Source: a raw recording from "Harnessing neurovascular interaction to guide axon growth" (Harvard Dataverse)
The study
The authors grow microvessels from human brain endothelial cells (hCMEC/D3, unlabelled) and GFP-labelled human brain pericytes in collagen/hyaluronan hydrogels inside microfluidic devices, as scaffolds for spinal cord injury research. Part of the work tests the vessels' barrier function. No neurons or axons are described in this assay.

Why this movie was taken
It is one of several stage positions in one device; fields may overlap, and not every field need contain a lumen. The file name indicates a high-hyaluronan gel grown without flow (static) and names no thrombin; other recordings add 10 U/mL thrombin to disrupt the barrier, but are not matched pairs. 4-kDa FITC-dextran is perfused through the gel, outside the vessels. Grey is 488 nm fluorescence: GFP (bright cells) and dextran (diffuse) share this channel; cells or lumens that exclude dye look dark. Single confocal plane, 39 frames, 92.7 s apart, 0 to 58.7 min; 0.82 µm/pixel (field about 630 µm). Culture day 5 per the paper. Time 0 is the first frame; perfusion onset and pump rate are unrecorded. Contrast is fixed (gamma 0.7), images are smoothed and shrunk, and frames are not registered, so gel or focus drift can shift cells or move them out of plane.

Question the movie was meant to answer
How does dextran signal change over time outside and inside any microvessel lumens in this field?

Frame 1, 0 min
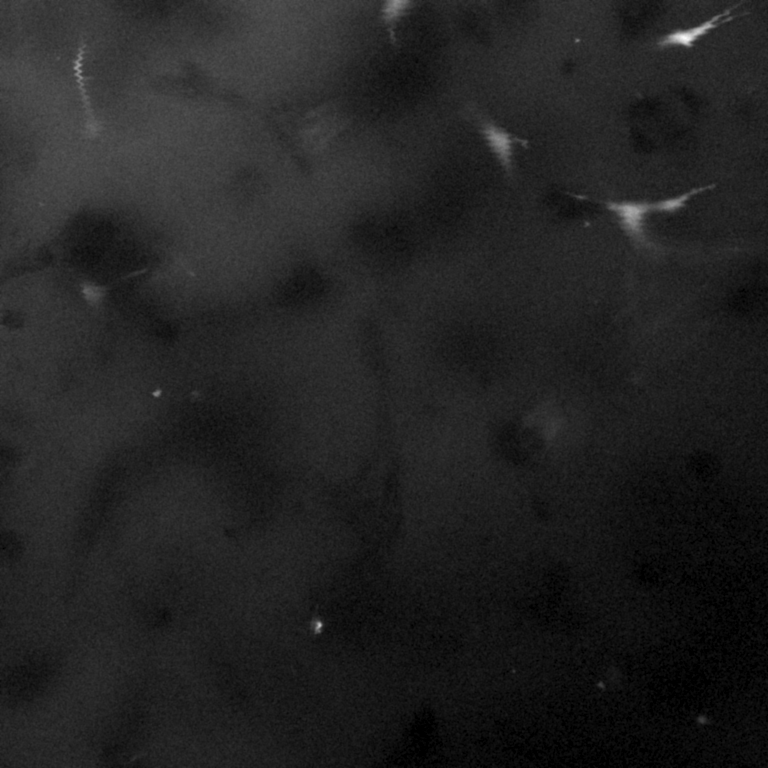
Human brain endothelial cells have been left to assemble into microvessels inside a collagen gel rich in hyaluronan, alongside GFP-labelled pericytes. In the brain, endothelial cells sealed by tight junctions restrict what passes between blood and tissue, and pericytes pressed against them help maintain that seal. This assay tests the seal from outside in: 4-kDa dextran, small enough to diffuse readily through hydrated gel, is supplied around the vessels. A closed wall should keep a lumen dark while the gel brightens; a leaky wall should let the lumen catch up.

Some dextran has probably already entered the gel, because a weak haze is strongest around the pericyte with a long thin process and fades toward the opposite corner, as a front still spreading would, though uneven illumination could contribute. The few pericytes in focus are spread and branched, one extending three arms, so they have engaged the matrix; none clearly wraps a vessel. Unlabelled structures exclude the haze: rounded dark bodies, a large one beside a small pericyte, and faint curved bands. These could be endothelial cells, clusters or lumens cut by the focal plane, and one plane cannot yet separate them. Barrier function is therefore still untested here.

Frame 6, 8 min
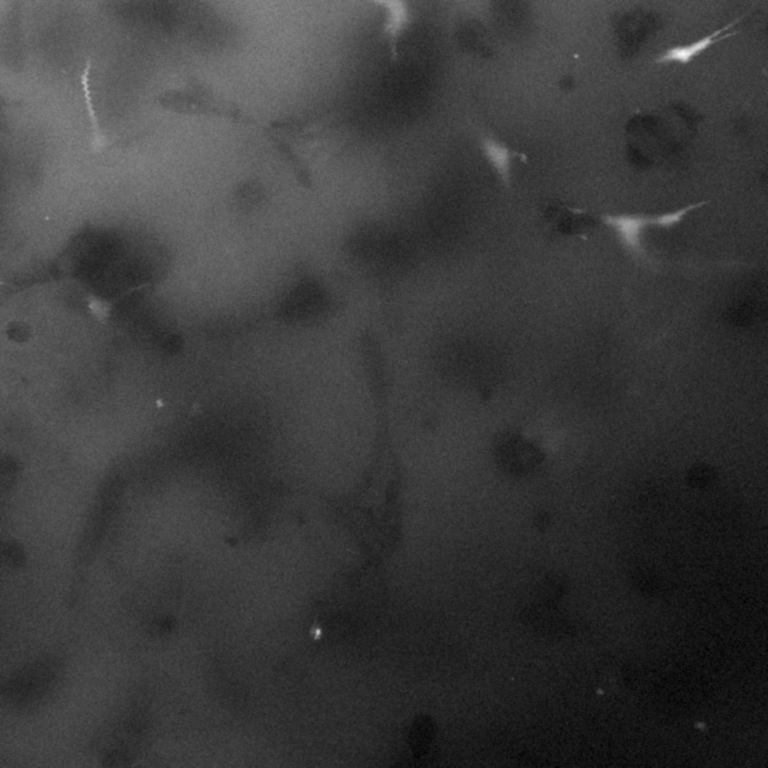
Dextran is loading the gel steadily: the haze rises in every interval, most around the pericyte with the long process and least toward the opposite corner. The rise confirms that dye is arriving. The persistent slope fits a source on that side, because 4-kDa dextran in hydrated gel should need minutes to spread over hundreds of micrometres (a free diffusion coefficient near 1.5 × 10⁻⁶ cm²/s is reported [PMC3821608]), though uneven illumination could still exaggerate it.

Against the brighter matrix, the unlabelled cells stand out as dye-excluding shapes. The large dark body now shows two arms, with the small pericyte lying beside their junction, and a thin branched strand resolves nearby. These are probably endothelial clusters or cords, but cell bodies exclude dextran too, so darkness alone does not prove a sealed lumen. The large body has lightened slightly while staying darker than its surroundings; slow entry or out-of-focus dye above and below could explain this.

The pericytes keep their shapes but are carried about 10 µm along with the unlabelled cells around them, so they are not migrating. The shift is nearly twice as large on the side of the long-process and three-armed pericytes as on the opposite side. A rigid stage drift would move everything equally, so the gel itself is probably deforming.

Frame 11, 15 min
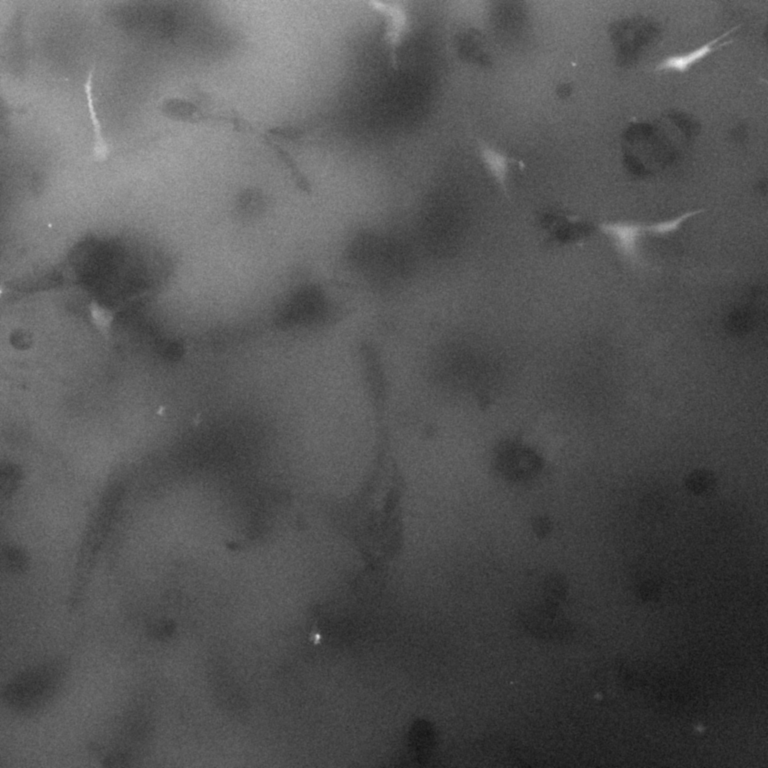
Dextran is still diffusing through the gel and now reaches the far side clearly: the corner that was nearly black at 8 min carries a visible haze, while the side near the long-process pericyte stays brightest. The far corner is now filling faster than before, whereas filling near the source has begun to slow. That lag is expected of a spreading dye; uneven illumination alone would scale both sides alike, so it probably explains only part of the slope.

The unlabelled structures still exclude dye. The large two-armed body lightens along with the gel but remains clearly darker, so nothing shows a wall giving way; out-of-focus dye could supply that lightening. Near the three-armed pericyte, a barrel-shaped group about 65 µm long, probably endothelial, has dark caps, a moderately dark middle and two paler bands that reach roughly 75–90% of the nearby gel's brightness. Those bands could be gel trapped between cells or a space open to the dye; they were already pale at 8 min, so no filling was caught.

The pericytes stay spread and move only as the gel around them shifts a further few micrometres. One lower arm fades and the curved band looks more streaked, which fits a slight focus shift better than remodelling.

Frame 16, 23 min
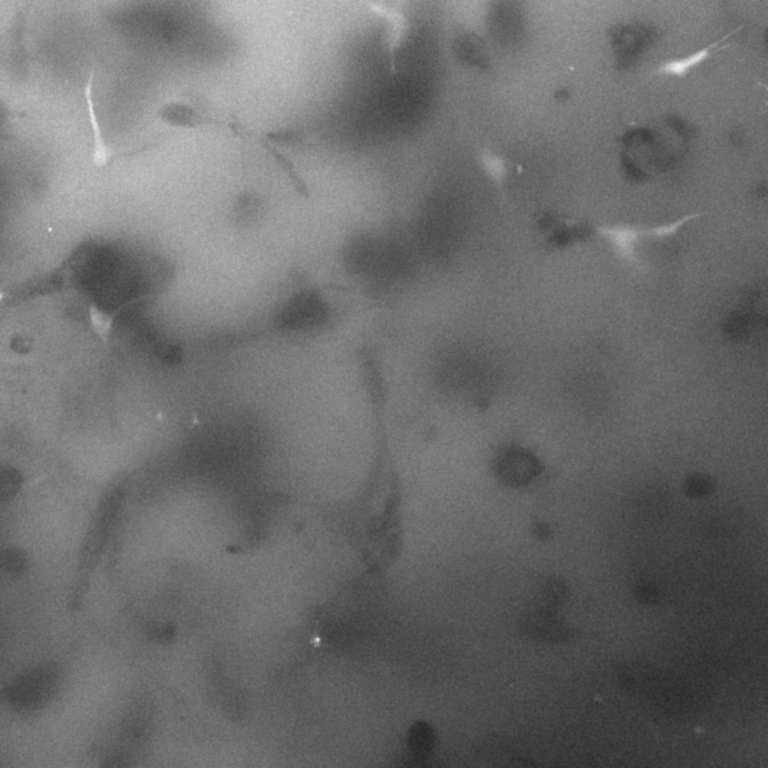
Dextran keeps accumulating around the cells at a steady pace, with no sudden step. The gel now glows more evenly: the far corner is still dimmest, but the middle and far side have brightened clearly, as expected while diffusion continues to supply regions away from the source.

The two-armed dark body, its arms and the branched strand still exclude dye relative to their surroundings. A dim band joins one arm to the neighbouring dark body, suggesting a continuous endothelial cord, although no distinct wall and lumen can be separated. The barrel-shaped group's pale bands brighten with the gel and its middle stays darker, so it gives no evidence of a barrier.

The small pericyte's fine process is now clear, arching over the junction of the large body and its arm. This is the best hint so far of pericyte–endothelial association, but overlap in depth could mimic contact. Beside the long-process pericyte, a fine thread that excludes dye runs from its cell body toward the branched strand. Because the thread is darker than the gel, it is probably an unlabelled endothelial process rather than a GFP-filled arm of the pericyte. Both near-side pericytes also stand out more strongly than at 15 min despite the brighter gel, so a slight focus shift probably revealed these details, rather than new growth.

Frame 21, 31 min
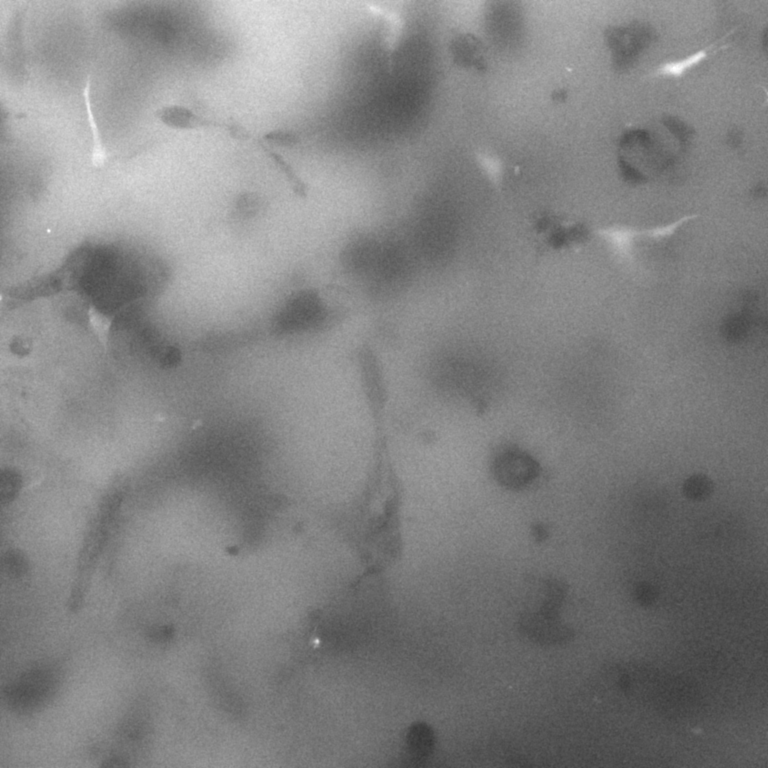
Dextran is still loading the gel steadily and without a step. The far corner remains dimmest but keeps brightening, so this gel has not reached a steady level after half an hour.

The two-armed body, its neighbour and the connecting band lighten yet stay darker than the gel around them, with no sudden filling that would mark a breached wall. Slow entry and dye above or below the plane remain indistinguishable.

A rounded body in the mid-field now shows a clearer dark rim around a greyer centre. At roughly 40 µm across, it is probably several endothelial cells rather than one, perhaps around a small cavity. Its centre was already paler at 23 min and still reaches only about 70% of the gel's brightness, so a dye-permeable lumen is possible but its filling was not seen.

The pericytes hold their shapes. The dye-excluding thread beside the long-process pericyte remains in place and still runs toward the branched strand, so it is a lasting cell process rather than a transient extension.

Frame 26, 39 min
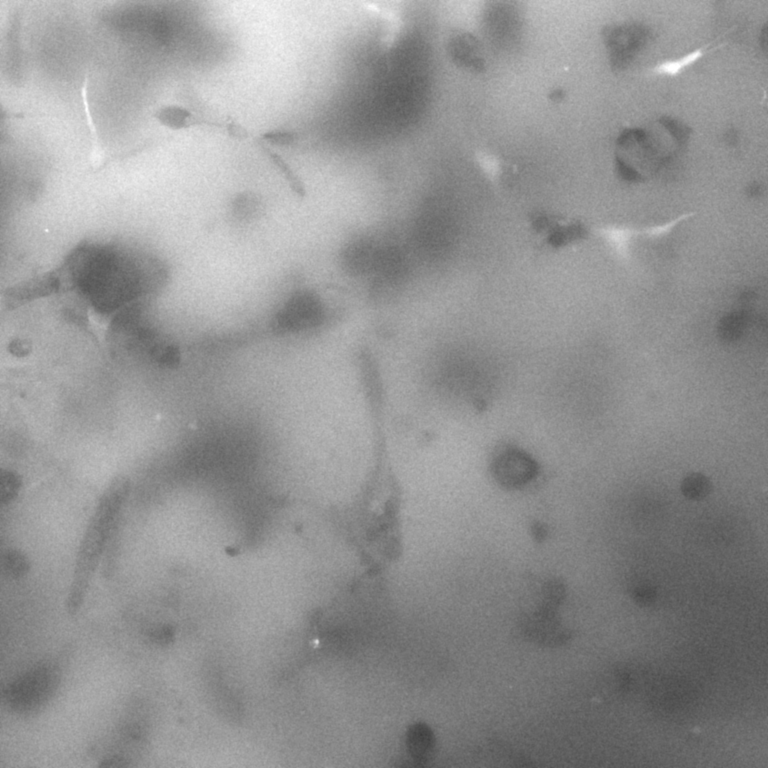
Dextran is still entering the gel almost everywhere, at nearly the same pace as before, with the far corner still dimmest. The gel has therefore not equilibrated with its supply.

The two-armed body, its neighbour and the connecting band keep their outlines and stay darker than the gel, so no wall visibly gives way. In the rounded mid-field body, the grey centre persists inside a clearer rim. It gets lighter along with the gel rather than catching up suddenly, so a cavity already open to dye, or dye above and below the cells, remains as plausible as slow leakage.

An elongated, granular body on the near side of the lower field now has crisper edges. At over 100 µm long, it is probably an endothelial cord or a very stretched cell, but it shows no separate lumen.

The dye-excluding thread beside the long-process pericyte is clearer against the brighter gel, which supports an unlabelled cell process. That pericyte's cell body and the small pericyte stand out less. Brighter dextran around dye-excluding cell bodies can hide their GFP, but the three-armed pericyte keeps its contrast as the gel around it brightens too, so a focus shift on the near side probably contributes.

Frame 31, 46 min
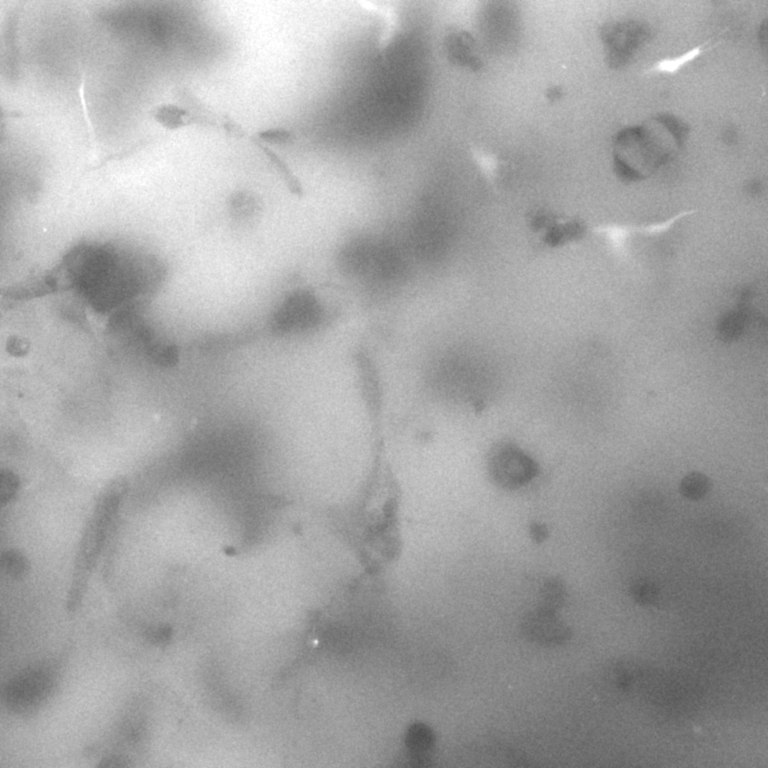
Dextran continues to accumulate without a step, and the gel is still not in equilibrium: averaged over the field, loading is as fast as in the previous interval, with filling near the long-process pericyte slower than at first while the far corner brightens but stays dimmest.

The two-armed body, its neighbour and the connecting band lighten slightly yet remain darker than the gel, as they would if cells still exclude dye. Small, rounded dark bodies on the far side, probably single cells with little room for a lumen, lighten too, keeping about the same fraction of the gel's brightness. That makes out-of-focus dye a likely contributor to the lightening of larger structures, though it cannot rule out some entry. The rounded mid-field body's centre stays near 70% of the gel's brightness, and the barrel-shaped group's pale bands near 90%; neither shows a delayed, sudden filling that would reveal a leaking wall.

The long-process pericyte's cell body now nearly merges with the haze while its process remains visible. Rising dextran around the cell can hide its GFP, but the three-armed pericyte has gained contrast over the same minutes, so a shift in focus probably contributes; nothing shows cell loss. No pericyte visibly migrates or detaches.

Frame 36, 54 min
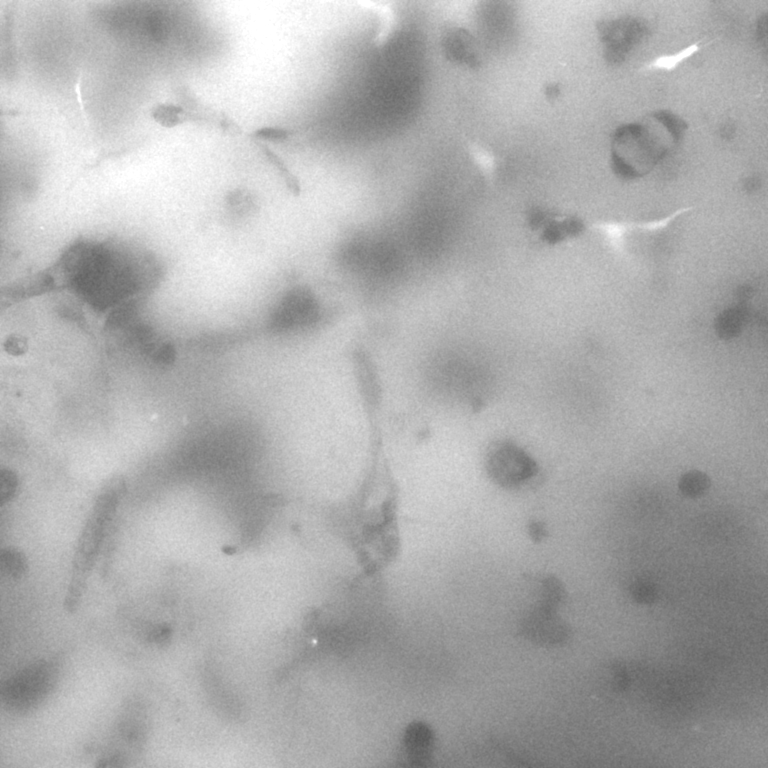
Dextran is still loading the gel, but for the first time the whole field slows: it brightens about a third more slowly than in the previous eight minutes. The haze still lifts across the middle and in the far corner, which remains dimmest, so the gradient has flattened without disappearing. The slower rise fits a gel drawing closer to the level of its supply, although a weaker supply would look similar.

The two-armed body, its neighbour and the connecting band remain darker than the gel, with no sudden filling. The cells themselves still exclude dye, but this says little about their junctions because no wall and lumen can be told apart here. In the rounded mid-field body, the pale centre is still discernible but its rim becomes uneven, with the far side much darker than the near side. A slightly different optical section through a cell cluster would explain this, and it leaves a cavity possible but unproven. The barrel-shaped group's pale bands are almost as bright as the nearby gel and sharply bounded by its dark caps.

The small pericyte's body now almost blends into the haze, while its fine process still arches over the junction, and the lower part of the long process fades. Both cell bodies lose about a third of their contrast while the gel around them brightens by well under a tenth, so a focus shift probably adds to masking by dextran; retraction is not needed.

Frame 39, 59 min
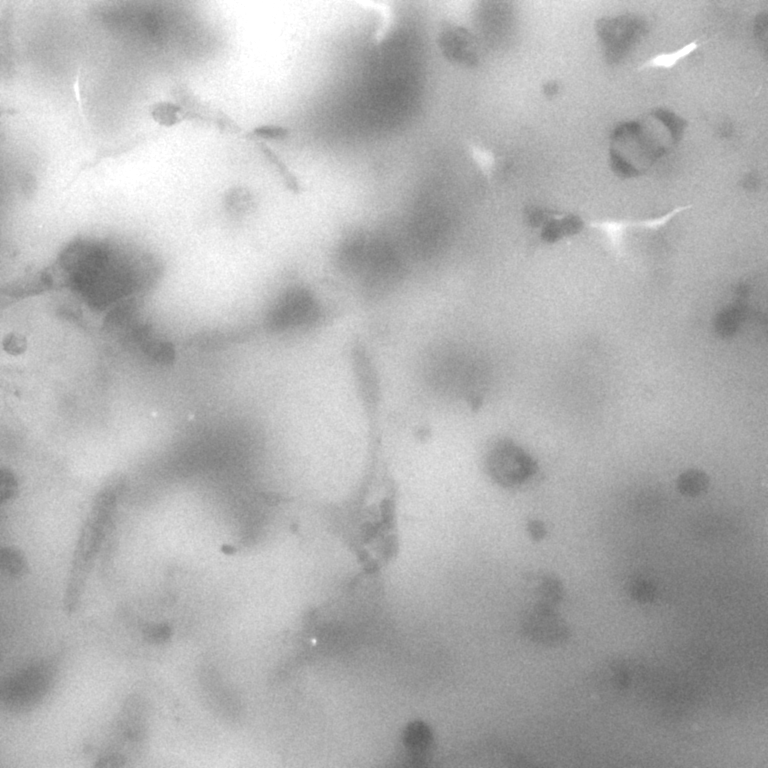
Dextran loading is slowing further but has not stopped: over the last five minutes the gel still brightens slightly, at well under half its peak rate, and the far corner gains proportionally more than the source side while remaining dimmest. Continued supply from one side could maintain that gradient, as could uneven illumination, so the slowdown does not prove equilibrium.

The two-armed body, its neighbour and the connecting band still exclude dye, with no filling event. The rounded mid-field body stays lopsided: its far side is dark, but its near side is now as pale as the centre, so it no longer shows a complete rim. This favours a changing section through a cell cluster and leaves a small dye-permeable cavity possible but unproven. The barrel-shaped group's pale bands stay close to the gel's brightness.

The pericytes stay spread, and the small one's fine process still arches over the endothelial junction. Over the hour, then, dextran rose outside the cells, nearly steadily across the field for about 46 min and then more slowly. Because no lumen with a distinct wall was resolved, this field establishes neither a tight barrier nor a leaky one.

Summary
Brain endothelial cells and GFP-labelled pericytes share a hydrogel into which 4-kDa dextran is spreading from outside any vessels. At 0 min the gel holds only a weak haze. By 15 min the dye has reached the far corner, and by 31 min the whole matrix glows. Averaged over the field, loading stays nearly steady until about 46 min, then slows to well under half its peak rate by 59 min without stopping. The long-process pericyte's side fills fastest at first and slows early, whereas the far corner fills fastest between about 15 and 31 min. That lag is consistent with spread from the long-process side, though uneven illumination may contribute to the slope.

Endothelial-like bodies and strands exclude dextran throughout, lightening as the gel does without any sudden filling. Lightening of small rounded cells suggests that out-of-focus dye accounts for part of this. The pericytes remain spread and branched without visible migration relative to the gel. After about 31 min the cell bodies of the long-process and small pericytes fade into the haze. Dextran sharing their channel can hide GFP, but the three-armed pericyte regains contrast over the same period, so focus probably contributes. Barrier function depends on a sealed wall around a lumen, and no such wall was resolved.

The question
Partly answered. Outside the cells the answer is clear: dextran rises nearly steadily from 0 to 46 min, then more slowly to 59 min, with a gradient that flattens in relative terms but persists. Inside lumens it is unanswered. The rounded mid-field body's centre holds near 70% of the gel's brightness from 15 min, and its rim is incomplete by 59 min. The pale bands of the barrel-shaped group near the three-armed pericyte rise from roughly 75–90% of the gel at 15 min to about 90% at 59 min, while its outline also sharpens. Neither shows a continuous wall around a confirmed lumen. These pale areas could be open cavities, trapped gel, leaky lumens or cells blurred through depth. Dark bodies cannot stand in for sealed vessels, because intact cells exclude dextran too. This field therefore shows neither a tight nor a leaky barrier.

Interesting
1. The long strand in the mid-field ends in a body that is streaked at 15 min but appears gradually divided into dark lumps and pale pockets by 59 min. Endothelial vacuoles forming a lumen, or a dying cell fragmenting, could produce this; so could focus drift or better contrast as dye accumulates. Confidence is low. Z-stacks with membrane, VE-cadherin and caspase labels would separate these.

2. Two pericytes lie close to unlabelled cells. A thin GFP-bright segment beside the three-armed pericyte crosses a dark, lobed cluster from 0 min and sits in its notch at 46–59 min. A dye-excluding thread, clear from 23 min, runs from the long-process pericyte's cell body toward the branched dark strand and may be an endothelial process. Both may be early pericyte–endothelial associations. Confidence is moderate for proximity, low for contact. Labelling endothelium and basement membrane in three dimensions would test it.

3. The gel deforms as dye enters. Its cells are carried about 20 µm in 31 min, quickly at first, and then drift partly back; their spacing shrinks by 2–3%. Three other fields from the same recording set show a similar early movement. Pressure or swelling changes at the start of perfusion, warming, or depth drift could cause this, so flow may help carry dextran. The zigzag outline of the long-process pericyte in some early frames is line-to-line scan jitter, also seen in other fields, and is not a shape change. Confidence is high for motion, moderate for deformation, low for cause. Tracking embedded beads in three dimensions with the pump on and off would test this.

